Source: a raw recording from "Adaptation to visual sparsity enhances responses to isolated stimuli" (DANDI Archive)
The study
The authors image genetically targeted neurons of the motion-vision pathways in the optic lobe of living, head-fixed Drosophila by two-photon microscopy while the fly views light and dark patterns. They ask whether and how responses depend on stimulus sparsity, that is, whether contrast changes are rare and isolated or dense. The optic lobe is built of repeating columns, with neighbouring columns serving neighbouring points of the visual field.

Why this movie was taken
It is one of many recordings across cell types, not chosen for what it shows. Mi1 neurons (ON-pathway medulla cells) express GCaMP6f (brighter = more calcium; metadata: +;UASGC6f;R19F01) in a female, 2-7 days old. One optical plane. Top: fluorescence. Bottom: difference from each pixel's median in this clip (grey none, white brighter, black dimmer). The clip is about one minute (0 to 59.69 s, 195 frames, about 0.31 s each, 4 raw frames averaged), starting 8.2 min into a 15 min recording; times assume 13 frames/s (the file also gives 3). Stimulus identity and timing are not recorded; scale is unknown. Background was subtracted and images smoothed; no bleaching correction was added. Speckle is photon noise, paired black and white edges may be tissue motion, faint stripes stray stimulus light.

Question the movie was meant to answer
Does Mi1 calcium change during visual stimulation, and if so when, where and in which direction?

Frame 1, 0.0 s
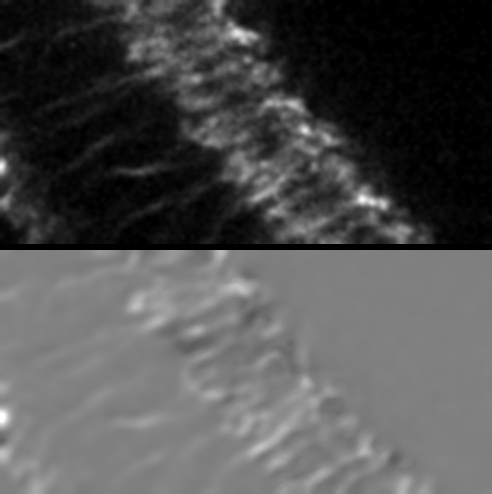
Mi1 neurons are columnar cells of the fly's ON motion pathway, roughly one per medulla column, so neighbouring cells report neighbouring points in visual space. From other work, light hyperpolarises L1, which then releases less inhibitory glutamate; Mi1 depolarises, takes in calcium and excites direction-selective T4 dendrites. That sign change is not L1's alone, because GABA receptors contribute and mainly support the sustained response (PMC6845231). Here GCaMP6f reports Mi1 calcium while the fly views patterns of unknown timing, to ask whether, where and in which direction it changes.

Mi1 makes dendrites in M1 and M5 and sends an axon to M9 and M10, where T4 lies (PMC5991427). The labelled band is only about two to three column widths thick and has two dense margins, so it is probably the M9/M10 arbors alone. The thin neurites entering one side, spaced about one column apart, would then be Mi1 shafts arriving from M5, and the spots at the edge of the field M5 arbors; cell-body fibres and somata remain possible.

Several streaks, the neurites and the edge spots sit above their clip median, but the tissue lies about a sixth of a column from its usual position, which alone pairs bright with dark edges and slides the edge spots further into the field. One frame cannot identify a visual response.

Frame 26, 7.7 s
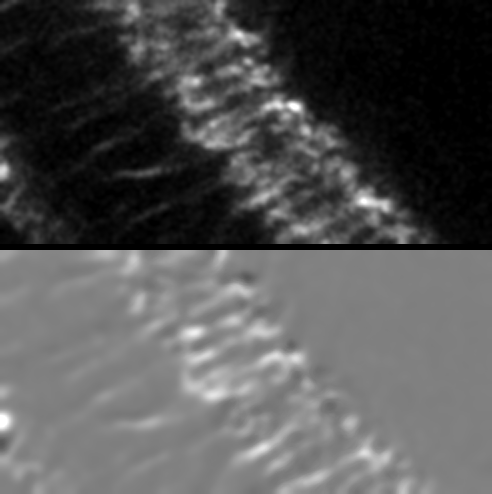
Mi1 calcium rises and falls together across many columns, in two large rises with smaller flickers before the first. After brief gains near 0.3 and 1.5 s, the arbors reach about 40% above median at 2.5 s, fall slightly below it by 4.3 s, most clearly along the margin opposite the neurites, and return to about 40% above at 6.5 s. By 7.7 s the rise is fading unevenly: mid-band columns stay raised while some neighbours just beyond are near median. The two rises also differ in balance, the first being stronger in those further columns.

The tissue shifts by up to about a tenth of a column with each large rise, but the arbors' gain remains when that shift is followed, so displacement is not its main cause. The neurites fluctuate too, rising between 4 and 5 s while the arbors are low, so they are not a still reference.

Brightening probably disinhibits Mi1 through L1, and renewed inhibition with calcium clearance would end each rise. Shared timing suggests broad or dense stimulation, but without a stimulus record, spontaneous or state-related activity remains possible.

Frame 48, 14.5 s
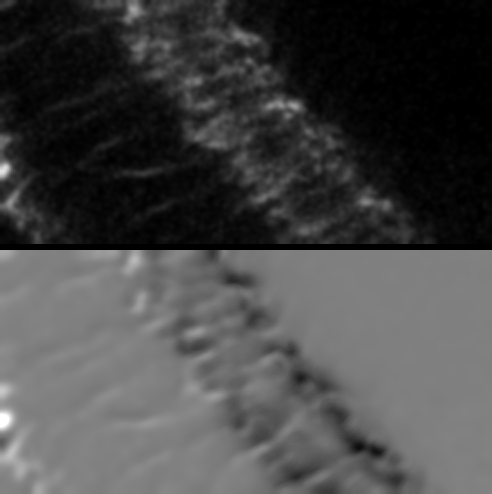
Mi1 calcium makes one brief peak, then climbs again and stays raised for a few seconds before dropping below its median almost everywhere. The brief peak at 8.6 s, about 40% above median, has gone by 9.2 s, with most of the fall in one 0.3 s step. The arbors recover by 9.8 s and remain raised through 12.3 s. GCaMP6f loses calcium at roughly 1 to 5 per second at 20 °C (PMC5138832), so the longer rise implies prolonged or repeated drive. Mi1 can also hold a calcium plateau during a 5 s flash (PMC6845231).

The final fall is uneven. At 13.2 s columns just beyond mid-band are already near or below median while mid-band columns remain raised, although both had been similarly high at 12.3 s; by 14.5 s both have dimmed. Local drive therefore probably ended earlier in the first group.

The deepest losses line the margin opposite the neurites, consistent with large calcium swings in a dense arbor layer. The tissue sits about a quarter of a column from its usual place throughout, so fixed bright-dark pairs and steadily bright edge spots reflect position. Darkening could drive this drop, but stimulus timing is unknown.

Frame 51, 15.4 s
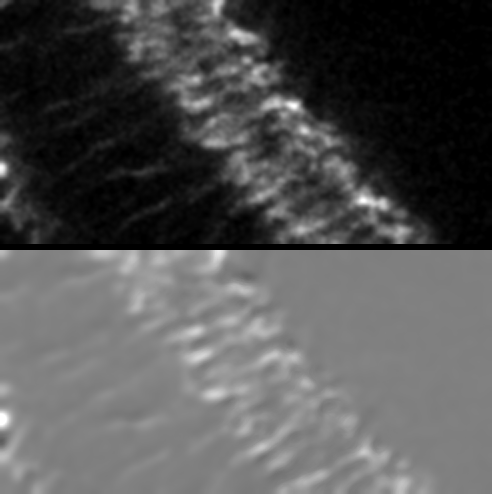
Mi1 calcium rebounds across the whole band, turning the deep trough into a rise above median within about a second. The trough eases only a little by 14.8 s. Most of the climb then comes in one step of about 0.3 s, and a smaller gain by 15.4 s suggests the rise is slowing.

Such an abrupt, shared upswing fits a common drive reaching many columns at once, probably a brightening that relieves inhibition of Mi1 and opens its voltage-gated calcium channels. Synchronised spontaneous activity is still possible.

Arbors at both margins recover, including the dense patches that had lost most. Near-end and mid-band columns are clearly raised at 15.1 s, while those further along are still around median and rise above it mainly by 15.4 s. That lag may only reflect their deeper starting point.

The neurites brighten with the arbors at 15.1 s, then settle back, as expected if calcium also rises in the shafts. The tissue moves part of the way back toward its usual place during this second, which reshapes local detail but does not produce the band-wide gain.

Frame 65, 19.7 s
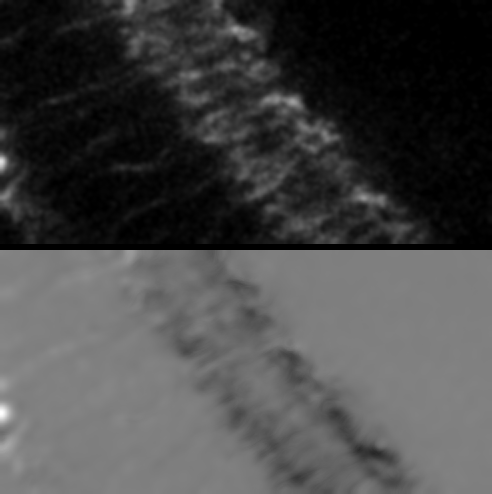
Mi1 calcium comes down from the shared rise in stages, ending in a trough across almost the whole band. The first drop, by 16.0 s, is strongest in the columns further along and along the margin opposite the neurites. A partial recovery at 16.6 to 16.9 s favours the near end, whose neurite-facing arbors stay about 15 to 30% above median to 18.5 s while calcium elsewhere ebbs; the whole band is lowest by 19.7 s.

This stepwise decline lasts several seconds, longer than GCaMP6f decay alone, so Mi1 probably keeps receiving weakening or intermittent drive until inhibition returns more fully. The near end may see different local contrast or keep its drive longer.

The tissue settles back toward its usual position over these seconds, by more than a tenth of a column. A thin streak that seems to stay bright further along disappears once that movement is followed, so it is not a column of its own.

At 19.7 s both margins lose most and the middle little, fitting two dense arbor layers. If the band holds the M9/M10 arbors and the neurites are their incoming shafts, the deeper-dimming margin is probably M10, where Mi1 contacts T4.

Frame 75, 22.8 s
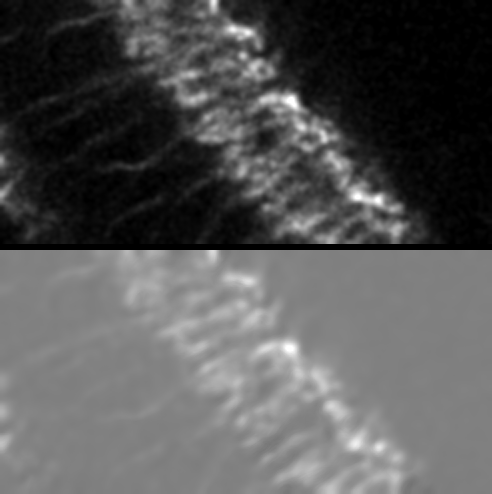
Mi1 calcium recovers from the trough, falls back, then surges across nearly every column. By 20.9 s the arbors are back at median and they rise modestly, by about a tenth, at 21.2 to 21.5 s. They fade by 21.8 s and are about a fifth below median at 22.2 s. The whole band then jumps to about 30% above by 22.8 s, nearly all of it in one 0.3 s step.

The fall after 21.5 s takes under a second, fitting GCaMP6f decay after brief drive, unlike the earlier prolonged rises. Mi1 thus probably follows a broad input that changes irregularly, with inhibition lifting and returning, though shared spontaneous activity remains possible.

The surge is slightly stronger along the margin opposite the neurites in most columns, the probable T4-contacting layer. Columns at the near end barely join the 22.2 s dip, while the unit before mid-band falls by nearly a third, hinting at local differences.

The neurites brighten with the surge, as expected if the shafts carry the same calcium signal. The edge spot dims and changes shape mainly as drifting tissue carries it toward the edge of the field.

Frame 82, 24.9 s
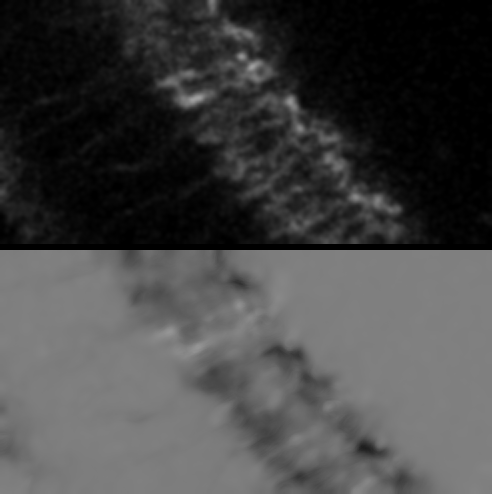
Mi1 columns now part company: the surge ends at different times along the band, so their calcium carries local as well as shared signals. Columns at the near end are fading by 23.1 s and below median by 23.4 s, while those further along still climb, including one intense patch in the probable T4-contacting layer. By 24.0 s these too have fallen back. A unit before mid-band about one column wide eases to about 15% above median at 23.7 s, then brightens again to about 60% above at 24.3 s, between columns lying near or below median, and is still raised at 24.6 s.

The unit spans the band, and signal at both margins rises in it, as expected if calcium rises through one Mi1 arbor. Its neighbours' opposite change favours local contrast, probably column-specific relief from inhibition, over uniform light alone.

By 24.9 s nearly all columns drop below median and this unit keeps only a lesser loss, suggesting inhibition returns broadly. Neurites dim with the near end while the tissue shifts slightly, so the near-far difference may be partly displacement, but movement would not make one column rise between falling ones.

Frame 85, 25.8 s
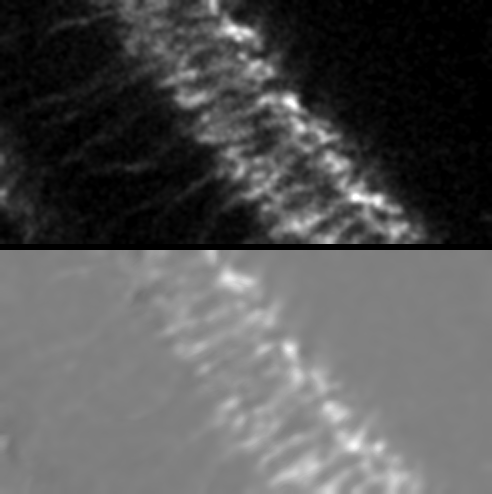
Mi1 calcium reaches its lowest point and then rebounds across nearly every column, so the columns that had parted company are again driven mostly together. The trough deepens to almost half below median at 25.2 s, the arbors climb about halfway back by 25.5 s, and most of the band is above median by 25.8 s. This 0.6 s upswing resembles the earlier surges and probably reflects another broad release from inhibition.

Recovery is not quite simultaneous. At 25.5 s the near-end patch in the probable T4-contacting layer is already back at median, while patches at mid-band and further along remain below. The near end also faded first in the last surge, so input may reach columns in sequence, but its shallower trough could explain the lead.

The unit that had stayed high never dips as far, losing a tenth to a fifth while most neighbours lose about half, and by 25.8 s its neighbours are close to it, so shared drive now masks that local difference. Neurites brighten with the arbors, which fits calcium rising along the shafts.

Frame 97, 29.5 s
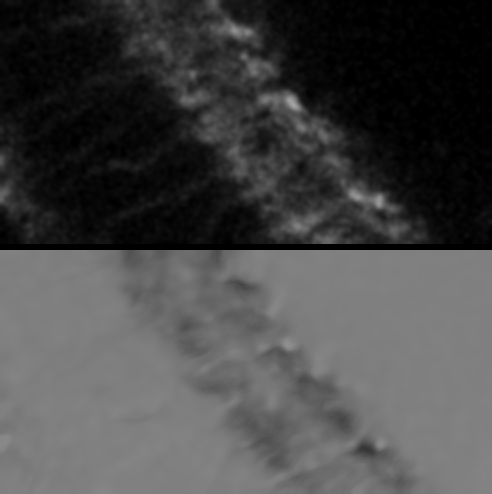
Mi1 calcium pulses twice, with the second rise lasting longer, before falling to a new trough. The shared surge has collapsed to about a fifth below median by 26.8 s, returns across most of the band to about 30% above by 27.1 s, then eases but stays mostly at or above median through 29.2 s. It is below median nearly everywhere by 29.5 s. The partial plateau outlasts GCaMP6f decay after one brief drive, so inhibition probably lifts repeatedly or returns gradually before the last sharp fall.

Columns differ during the declines. At 26.5 and 28.9 s those at the far end remain raised, while arbors at the near end's neurite-facing margin are already well below median. The near end's patch in the probable T4-contacting layer outlasts that margin, so a simple near-to-far sequence does not describe the decline. The tissue is displaced sideways at both moments, so part of this imbalance could be positional.

At 29.5 s the arbors and neurites are blurred as well as dim, by about a sixth of their fine contrast, so rapid movement exaggerates this trough. Losses still dominate across the band, which leaves some real calcium fall likely.

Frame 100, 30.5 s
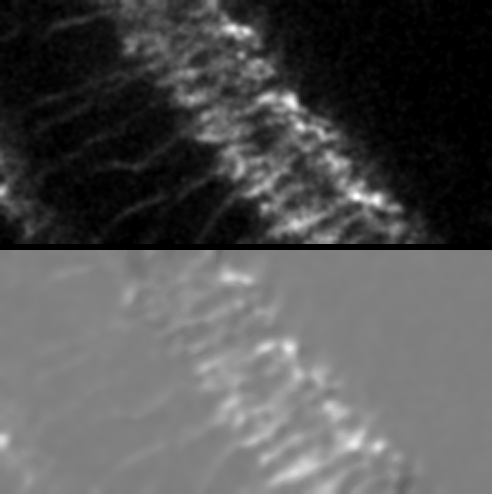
Mi1 calcium rebounds from the trough in one step of about 0.3 s, eases slightly, then rises again. By 29.8 s most arbors are above median. At 30.2 s the near end's neurite-facing margin slips about a fifth below it, while columns near the far end stay raised. By 30.5 s most columns are brighter again, with gains of up to about 30% in the probable T4-contacting layer. The shared jump fits renewed broad relief from inhibition, and the uneven sag fits local differences in input or in how long drive lasts.

The first step is partly recovery from the blurred frame before it, so its size is uncertain. The second rise is not: the arbors' fine pattern is as sharp at 30.5 s as in other surges, and the tissue has hardly moved. Neurites dim and brighten with both steps, which fits calcium in the shafts as well as in the arbors. Spontaneous or state-related activity is still possible.

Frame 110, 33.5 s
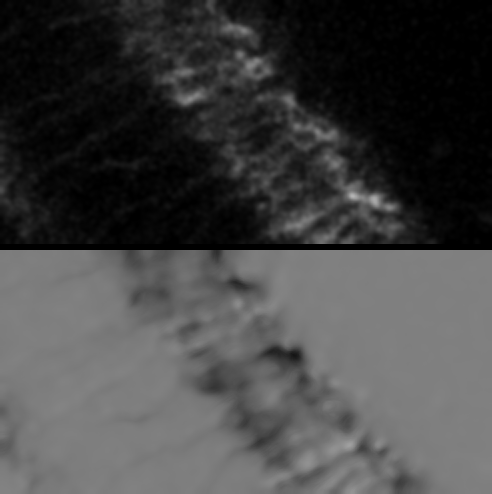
Mi1 columns share two calcium pulses, but the second is heavily weighted toward the far end, so local differences now shape its size as well as its timing. Calcium rises across the band to 31.1 s; by 31.4 s the near end is fading while far-end patches in the probable T4-contacting layer still climb. Most arbors are near or below median by 32.0 s, then rebound at 32.3 to 32.6 s.

At 32.9 s far-end columns are 70 to 90% above median and the unit before mid-band is also raised, while arbors beside it and at the near end's neurite-facing margin are already below median. The unit's position between dimmer columns suggests relief from inhibition that differs between columns, probably through local contrast. The gradient along the whole band is harder to read, because the tissue is displaced by about a tenth of a column while it lasts, although that shift is small for so large a gain.

By 33.5 s calcium has dropped broadly within about 0.6 s, fitting returning inhibition and GCaMP6f decay. The pre-mid-band unit and far-end arbors lose about a fifth, their neighbours about half. The arbor pattern stays sharp here, so blur does not explain the trough.

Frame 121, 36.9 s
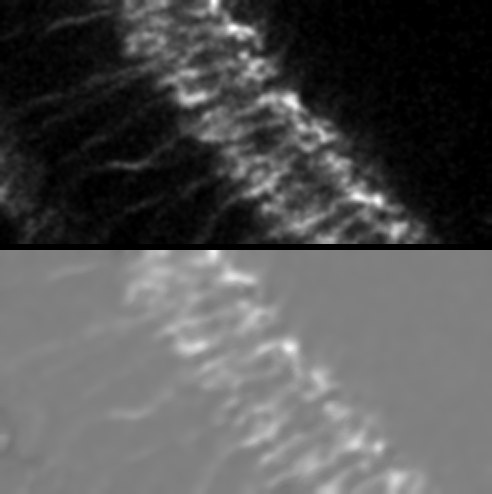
Mi1 columns recover unequally here, the near half returning while the far half stays deeply low. Calcium first rises at 34.2 s, strongest in the pre-mid-band unit and part of the near end, while columns just beyond the unit stay near or below median and the far half gains little. It wavers through 34.8 s, then drops about a third below median within about 0.3 s and falls further by 35.4 s.

Between 35.4 and 36.0 s near-half columns, including those that had missed the first rise, climb back to around median, while far-half columns stay about 55% below. The difference spans both dense layers. A light-dark boundary in visual space could cause this, lifting inhibition on one side only. However, the tissue shifts by about a tenth of a column as the near half recovers, so displacement or a change of plane may enlarge the split. The far half had already fallen before most of that shift, which favours a real calcium loss there.

After another dip at 36.3 s all columns surge together by 36.9 s, probably through renewed broad disinhibition. The arbor pattern is sharp and the tissue back in place, so focus does not explain this gain.

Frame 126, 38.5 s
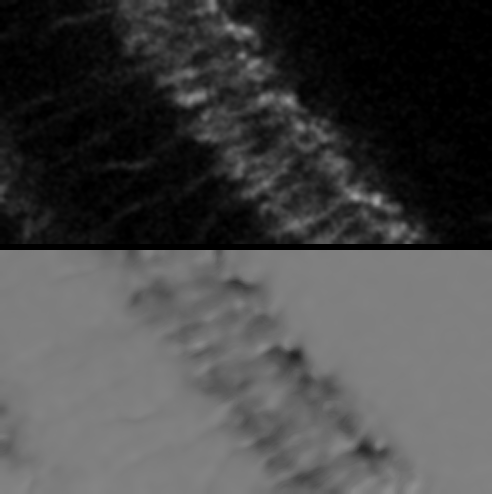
Mi1 columns sustain two shared calcium peaks, then drop together. The 36.9 s surge sags close to median by 37.2 s, rebounds to about a third above by 37.5 s, with the largest gains in far-half patches of the probable T4-contacting layer, and ebbs through 38.2 s. The near end's neurite-facing margin fades first and is slightly below median by 38.2 s, while the farthest arbors stay raised, so local drive may still set how long each column responds. Repeated broad relief from inhibition could produce the peaks.

By 38.5 s almost the whole band has fallen about a third below median in one 0.3 s step, with only the farthest arbors losing less. Returning inhibition and calcium clearance can account for this. A loss of nearly 40% in that time lies within GCaMP6f's reported rate of 1 to 5 per second (PMC5138832), and the arbors keep their fine pattern and position, so focus loss is a poor explanation. Neurites dim and recover with the arbors here and around 37.2 s, as expected if calcium falls in the shafts too.

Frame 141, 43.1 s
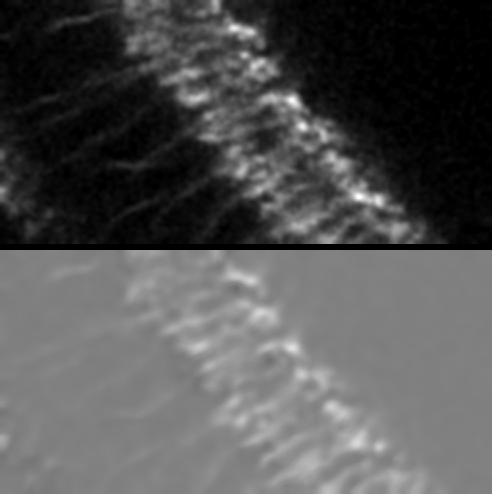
Mi1 calcium peaks weakly across most of the band at 39.1 s, is back near median by 39.4 s and falls to one of its deepest troughs, more than half below, by 40.6 s. One column-like unit then recovers ahead of its neighbours before a renewed population surge. The fall takes about 1.5 s in two steps, compatible with returning inhibition, calcium clearance and GCaMP6f decay. Both dense layers lose most. Displacement of about a tenth of a column and slight softening of the arbor pattern at 40.6 s may deepen the last part, but the first large drop, at 39.7 s, precedes that movement. The same movement carries the edge spot further into the field, so its brightening is not a focus check.

At 40.9 s the pre-mid-band unit is already near median while most of the band is a quarter to a half below. By 41.2 s the near half is around median and the far half lags. At 42.5 s the unit is again near median in both layers while its neighbours have lost about a third. Its repeated independence suggests a different local contrast history, or stronger responsiveness, in those columns.

By 43.1 s nearly all columns surge, probably through broad disinhibition.

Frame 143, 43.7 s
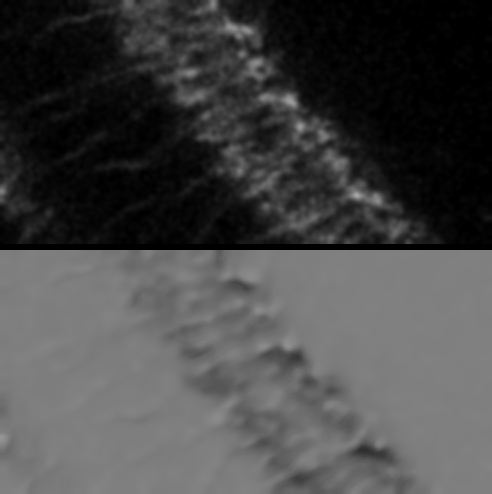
Mi1 calcium leaves its shared surge in two phases, easing by 43.4 s while nearly all columns stay above median, then dropping about 30% below it across most of the band by 43.7 s. The slow start followed by a sudden fall suggests that drive weakened before inhibition returned more fully, perhaps at a broad darkening. No column group stays clearly raised, and even the pre-mid-band unit that often acted alone dims with its neighbours, so shared input probably dominates here.

The deepest losses are in patches of the probable T4-contacting layer and along the neurite-facing margin around mid-band. Several patches pair a dark edge with a bright one, so a small tissue shift exaggerates local losses. Following that shift leaves the fall almost unchanged in every column and both layers, and the arbors keep their fine pattern, which supports a real calcium fall. A loss of about a third in 0.3 s is within what GCaMP6f can report. Neurites dim as well, as expected if calcium falls along the whole shaft.

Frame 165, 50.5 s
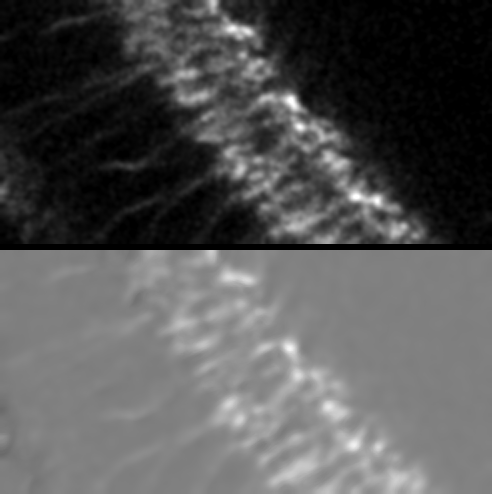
Mi1 calcium swings across the band through three rises, each from a trough near half below median, but the pre-mid-band unit does not simply follow its neighbours. The first trough, at 44.0 to 44.3 s, is followed by a rise at 45.8 to 46.2 s. After the 46.8 s trough calcium jumps at 47.4 s and holds near or above median to 48.3 s, and after the 49.5 s trough nearly all columns rise again by 50.5 s.

The unit often recovers first. At 44.3 s it is only 7 to 21% below median while neighbours lose a third to a half or more. At 46.8 s it has fallen as deeply as the rest, yet by 47.1 s it has regained about half that loss. At 49.5 s it is again as low as the others, and by 49.8 s it is near median while those just beyond are about half below. It is slow once, staying just below median at 45.8 s while both ends of the band are raised.

Leading some rises and lagging another fits a different local contrast history better than simply stronger responsiveness. Local differences in L1's inhibition could produce this on top of broad drive.

Neurites follow most of these swings, and the arbors keep their pattern at 47.1 and 50.5 s, supporting real calcium changes.

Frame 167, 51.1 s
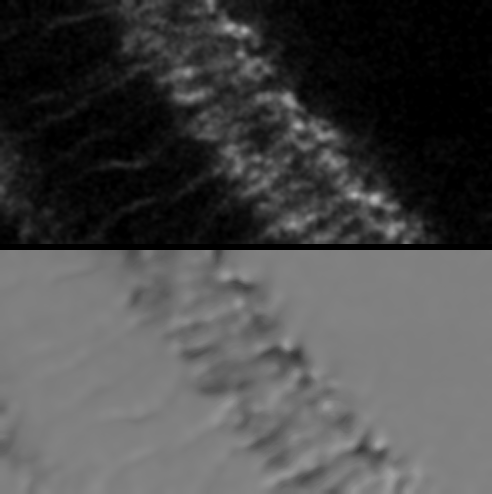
Mi1 calcium leaves the shared surge within about 0.6 s, and the two arbor layers do not leave it together. By 50.8 s the near end's neurite-facing margin and part of that margin around mid-band are already below median, while the probable T4-contacting layer and most far-half columns remain at or above it. By 51.1 s the fall has spread through most of the band, to about a quarter below median, leaving only scattered traces at the far end.

Returning L1 inhibition with calcium clearance would explain the broad loss. The near end's neurite-facing margin also faded first after earlier surges, but it had hardly risen in this one, and its early fades have tended to come when the tissue moves sideways in the same direction, as it begins to here. A smaller initial rise and displacement therefore explain its early loss at least as well as faster clearance or weaker drive in that layer.

Along the probable T4-contacting layer, patches pair dark and bright edges, so displacement exaggerates the deepest losses there. Broad dimming between the paired edges, with the arbor pattern intact, still favours some real calcium fall.

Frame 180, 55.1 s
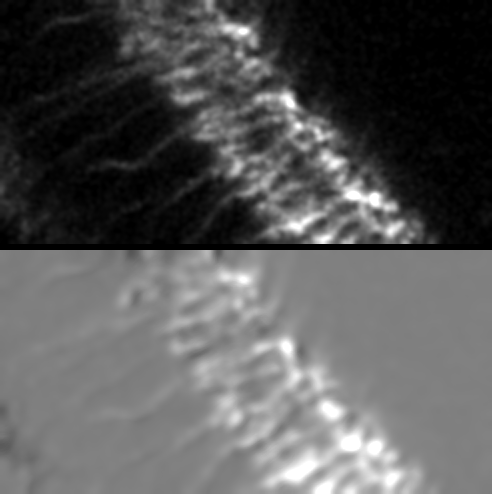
Mi1 calcium cycles through one weak recovery and two stronger rises, ending in the clip's largest surge, concentrated in the far half. Arbors return to near median by 52.0 s, dip to nearly 40% below at 52.3 s and rise by 52.9 s, while part of the neurite-facing margin before mid-band stays low. By 53.8 s nearly the whole band is about half below median. Losses span both layers with little matching gain, and the neurites stay visible, so returning inhibition and calcium clearance explain this trough better than displacement.

At 54.5 s a neurite-facing patch just beyond mid-band is already raised, while much of the opposite layer is near or below median. The surge spreads by 54.8 s and reaches about 43% above median by 55.1 s, with far-half columns 70 to 100% up and the near end's neurite-facing arbors not raised. Neurites brighten with the rise to 54.8 s. The last gain is probably mostly calcium, from broad disinhibition with stronger local drive at the far end, but the tissue moves by about a tenth of a column by 55.1 s and may steepen that gradient; the same shift slides the edge spots out of the field. So large a rise this late argues against bleaching dominating the signal.

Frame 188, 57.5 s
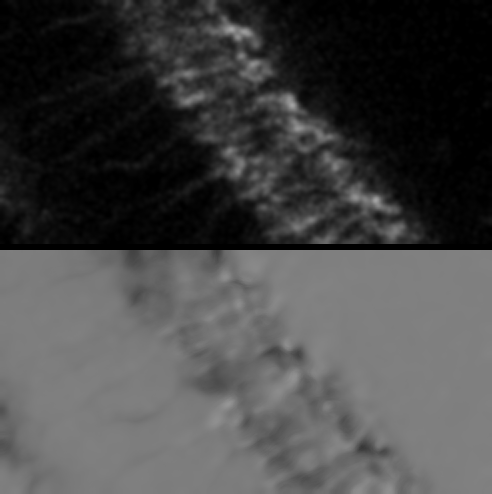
Mi1 calcium stays up for about 2 s through a second shared pulse, then falls across nearly the whole band. The far half holds its strong surge to 55.4 s and ebbs to 56.3 s. Most columns then rise again to 56.9 s, when the band averages about a third above median, and ease by 57.2 s. At the near end only the probable T4-contacting layer joins this second pulse clearly; its outermost neurite-facing arbors stay about a third below median throughout. Renewed relief from inhibition could produce the pulse.

Around mid-band, a neurite-facing group slips below median from 56.0 s, recovers briefly at 56.9 s and dips again, while the patch just beyond stays at or above median to 57.2 s. That contrast between neighbours may reflect local input. The tissue is displaced throughout, by up to about a sixth of a column at 55.7 s, and both low groups lose signal whenever it moves this way, so position or a change of plane is a strong alternative.

The last drop, to about 30% below median by 57.5 s, takes one 0.3 s step, within GCaMP6f's reach, and the arbors stay sharp, so returning inhibition can explain most of it. Neurites remain dim, partly through the displacement.

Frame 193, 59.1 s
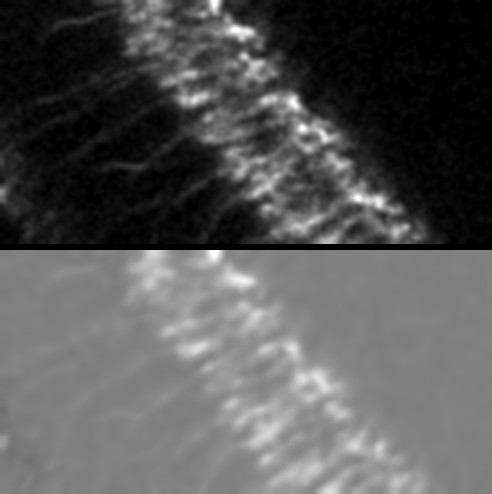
Mi1 columns recover in two halves again, then come together in a surge. After the shared drop, near-end arbors are still below median at 57.8 s, return to around it by 58.5 s and brighten by 58.8 s together with the pre-mid-band unit, while far-half columns sink to about half below in both dense layers and stay low through 58.5 s. The far half approaches median only at 58.8 s and joins strongly by 59.1 s, so its recovery trails the near end by about 0.6 s.

Inhibition may have lifted earlier for the near-end columns, as local contrast or a boundary passing across visual space could cause. The split resembles 35.7 s, and as then the tissue moves sideways while the near half recovers, so displacement or a change of plane may add to it. Distinct neurites do not exclude this, because neurites carry calcium signals of their own. Far-weighted surges such as 55.1 s argue against a fixed near-end advantage.

The final 0.3 s step probably reflects broad disinhibition, with arbors and neurites rising together and the arbor pattern sharp. Mi1 calcium clearly changes in both directions, but without stimulus timing its visual cause remains inferred.

